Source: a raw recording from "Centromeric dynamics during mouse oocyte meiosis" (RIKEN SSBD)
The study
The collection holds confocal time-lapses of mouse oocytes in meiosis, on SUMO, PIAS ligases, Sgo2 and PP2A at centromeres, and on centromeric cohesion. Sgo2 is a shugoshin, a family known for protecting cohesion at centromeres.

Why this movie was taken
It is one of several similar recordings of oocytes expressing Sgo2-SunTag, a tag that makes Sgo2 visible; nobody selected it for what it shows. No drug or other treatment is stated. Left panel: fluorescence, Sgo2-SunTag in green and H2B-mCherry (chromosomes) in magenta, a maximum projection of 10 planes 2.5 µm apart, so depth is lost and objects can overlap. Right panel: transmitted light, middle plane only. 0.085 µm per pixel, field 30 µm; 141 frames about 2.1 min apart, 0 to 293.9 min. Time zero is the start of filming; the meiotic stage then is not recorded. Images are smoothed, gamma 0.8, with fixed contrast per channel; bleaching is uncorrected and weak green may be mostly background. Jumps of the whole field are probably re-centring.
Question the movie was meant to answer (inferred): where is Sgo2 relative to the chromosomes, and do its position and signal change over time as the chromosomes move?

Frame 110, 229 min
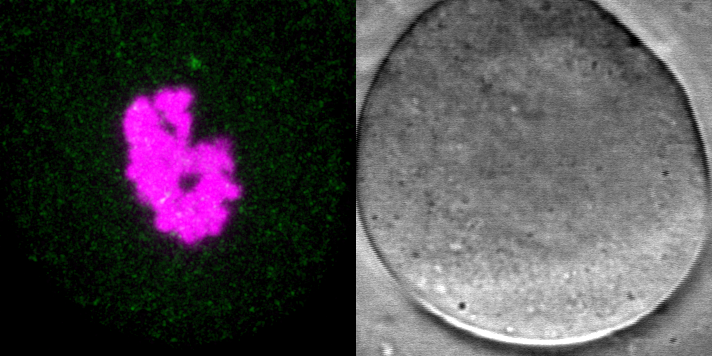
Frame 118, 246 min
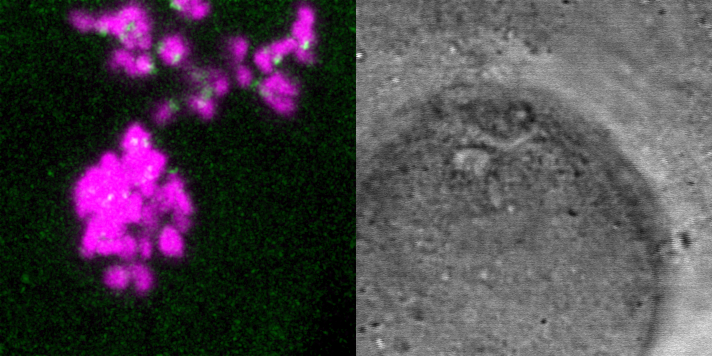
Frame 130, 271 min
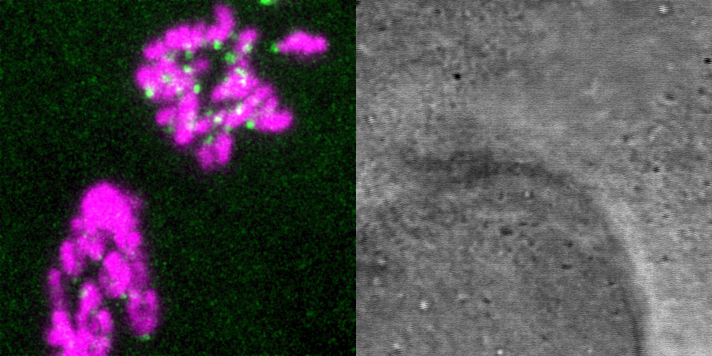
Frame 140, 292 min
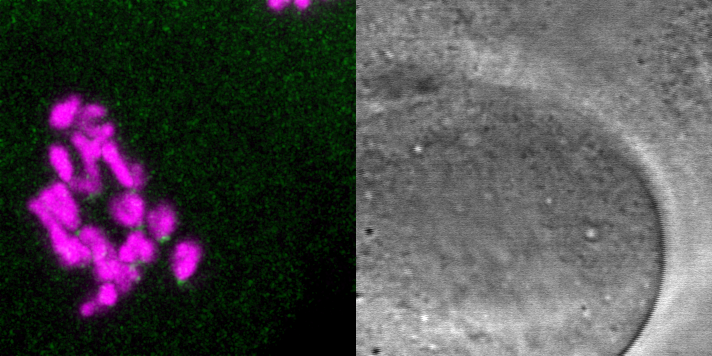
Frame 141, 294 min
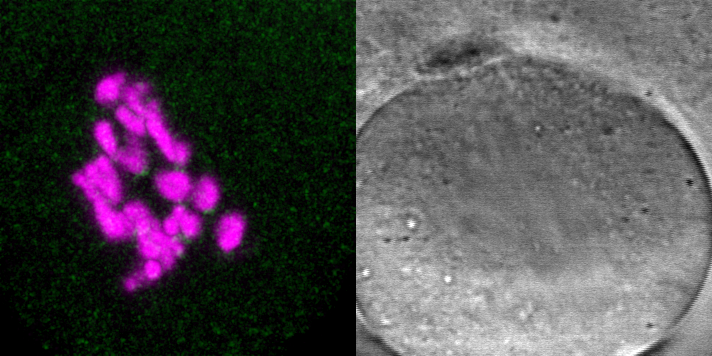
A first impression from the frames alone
Sister sets from one division regain Sgo2 unequally. Seen: in the same frames the ring carries many bright Sgo2 foci, while the set in the rounded compartment has fewer, dimmer ones, even on well separated bodies with comparable H2B signal. The earlier notes also find a dimmer Sgo2 haze around that set. Inference: the two daughters share chromatin history but differ in cytoplasm, so protein supply or centromeric kinase signalling may set Sgo2 loading. Depth and identity of the compartments remain uncertain.

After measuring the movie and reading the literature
Polar body chromosomes reload little Sgo2 after division
In one mouse egg cell filmed through its first meiotic division, chromosomes kept in the egg regained strong spots of a tagged cohesion-protecting protein (Sgo2) while their partners in the polar body regained only weak ones; a second egg agrees, and the cause is untested.

The tests that would settle the cause (endogenous Sgo2, a kinetochore marker, Bub1 and H2A-pT120, full-depth stacks) cannot be run on these movies. What can be said is narrower: in one oocyte the inequality is real, a second agrees, a third does not decide, a fourth does not show the polar-body set in the frames viewed.

At anaphase I the tagged Sgo2 foci vanish from both chromosome sets, in line with reported APC/C targeting of SGO2. The camera then follows the set inside a rounded compartment, the presumed first polar body. Its partner re-enters view around frame 116, in the larger cell.

In 21 of 21 frames (118-138) focus contrast is higher on the oocyte ring, 68 rising to 121 against 28-43, with 10-28 bright foci against 2-7. H2B is equally sharp in both and, early on, no dimmer in the polar body, so blur does not produce this. Isolated bodies agree in direction in 7 of 7 frames, with overlap at single bodies.

The polar body does reload: weak foci appear by frame 106, about 84 minutes after anaphase, then stay flat for about 70 minutes. The L3 oocyte set rises about fivefold in under 40 minutes after a similar lag. This suggests a stall, but compares one polar body with another cell.

Cytoplasmic green is also lower around the polar-body set in 20 of 21 frames. The focus gap is the larger one: focus-to-haze ratio is 4.5-7.1 on the ring against 2.2-3.3. That argues against supply alone in this oocyte, with the caution that SunTag haze can be free antibody.

In L3 (5 of 5 frames) the polar-body set has almost no foci, and blurring the oocyte set to the same H2B sharpness still leaves more contrast (29-54 against 17-24). There the oocyte set was tracked, which speaks against bleaching. But L3 polar-body haze is about four times lower, which fits limited supply. In L15 the matched test fails to separate the sets.

The movies are maximum projections of ten planes with smoothing, gamma and saturation. Saturation shrinks the gap. Projection could create part of it if some polar-body chromosomes lie outside the stack; this cannot be excluded, though the sharp H2B in the main movie makes it unlikely as the whole cause.

Weak M-phase return or loading signal in the polar body is my best inference, about 40%; reporter supply is close, about 30%. Sgo2 loading is known to need Bub1 and Mps1 activity. No paper that I read compares the two daughters; the source paper could not be opened. Because polar bodies are discarded and asymmetry is unsurprising, interest is modest.

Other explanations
1) Reporter supply (limited translation, clearance, or bleaching of a small closed volume): about 30%. FOR: haze gap in 20 of 21 main frames and in L3 and L15; main polar body was the tracked, repeatedly lit object in frames 74-116, and its haze fell from 15 at frame 66 to 7 at 78. AGAINST: that haze then recovered to 12-13 by 110-126 under continued illumination; the main focus gap is larger than the haze gap; in L3 the oocyte set was tracked instead and the sign is the same, so bleaching alone is unlikely.
2) Simple delay of the polar-body cycle: about 12%. FOR: polar-body chromatin stays clumped longer in the main movie and L15. AGAINST: early onset then plateau, one cell.
3) Depth or z-range: about 8% in the main movie (H2B equally sharp, no dimmer); blur excluded as sole cause in L3, not in L15. Loss of part of a set outside the 25 µm stack cannot be excluded.
4) Degenerating polar body: about 7%. AGAINST: intact outline, individualising chromosomes in the main movie.
5) Compartments swapped: under 3%. The rounded compartment nearly fits the 30 µm field, the other extends beyond it.

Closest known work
Nearest opened: PMC12017502 (passages): SGO2 is targeted for APC/C degradation in anaphase I in mouse oocytes. Same: loss at anaphase I. Left as new: unequal recovery in the two daughters. PMC8013787 (passages): Sgol2 between sister kinetochores in living metaphase II oocytes; same presence in the egg, no polar-body measurement in the passages returned. PMC5612927 (passages): Bub1 and Mps1 kinase activities required for centromeric Sgo2; a possible mechanism, polar-body set not compared in the passages. PMC12436617 (passages): Sgo2-PP2A and separase control over both divisions; no such comparison in the passages. PMC9337984 (abstract only): unequal mRNAs in the SECOND polar body; different cell and molecule. Only passages were read, so an incidental report elsewhere in these papers is possible.

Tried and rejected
Counting all weak peaks (threshold 18) gave equal densities in both sets because noise dominates; replaced by contrast percentiles and counts above 40 and 60. The measure detects a visible case: 80 at frame 64 to 15 at frame 70, the loss at anaphase. My first draft used equal haze at frame 118 to argue against supply; measured over 21 frames that holds in one, so it is withdrawn. L15 as a replicate was withdrawn after the sharpness-matched test. Frames 139-141 were not used for the ring, which leaves the field; ring counts from 134 on are truncated by the edge. Searches on polar-body translation and kinetochores found no matching report.

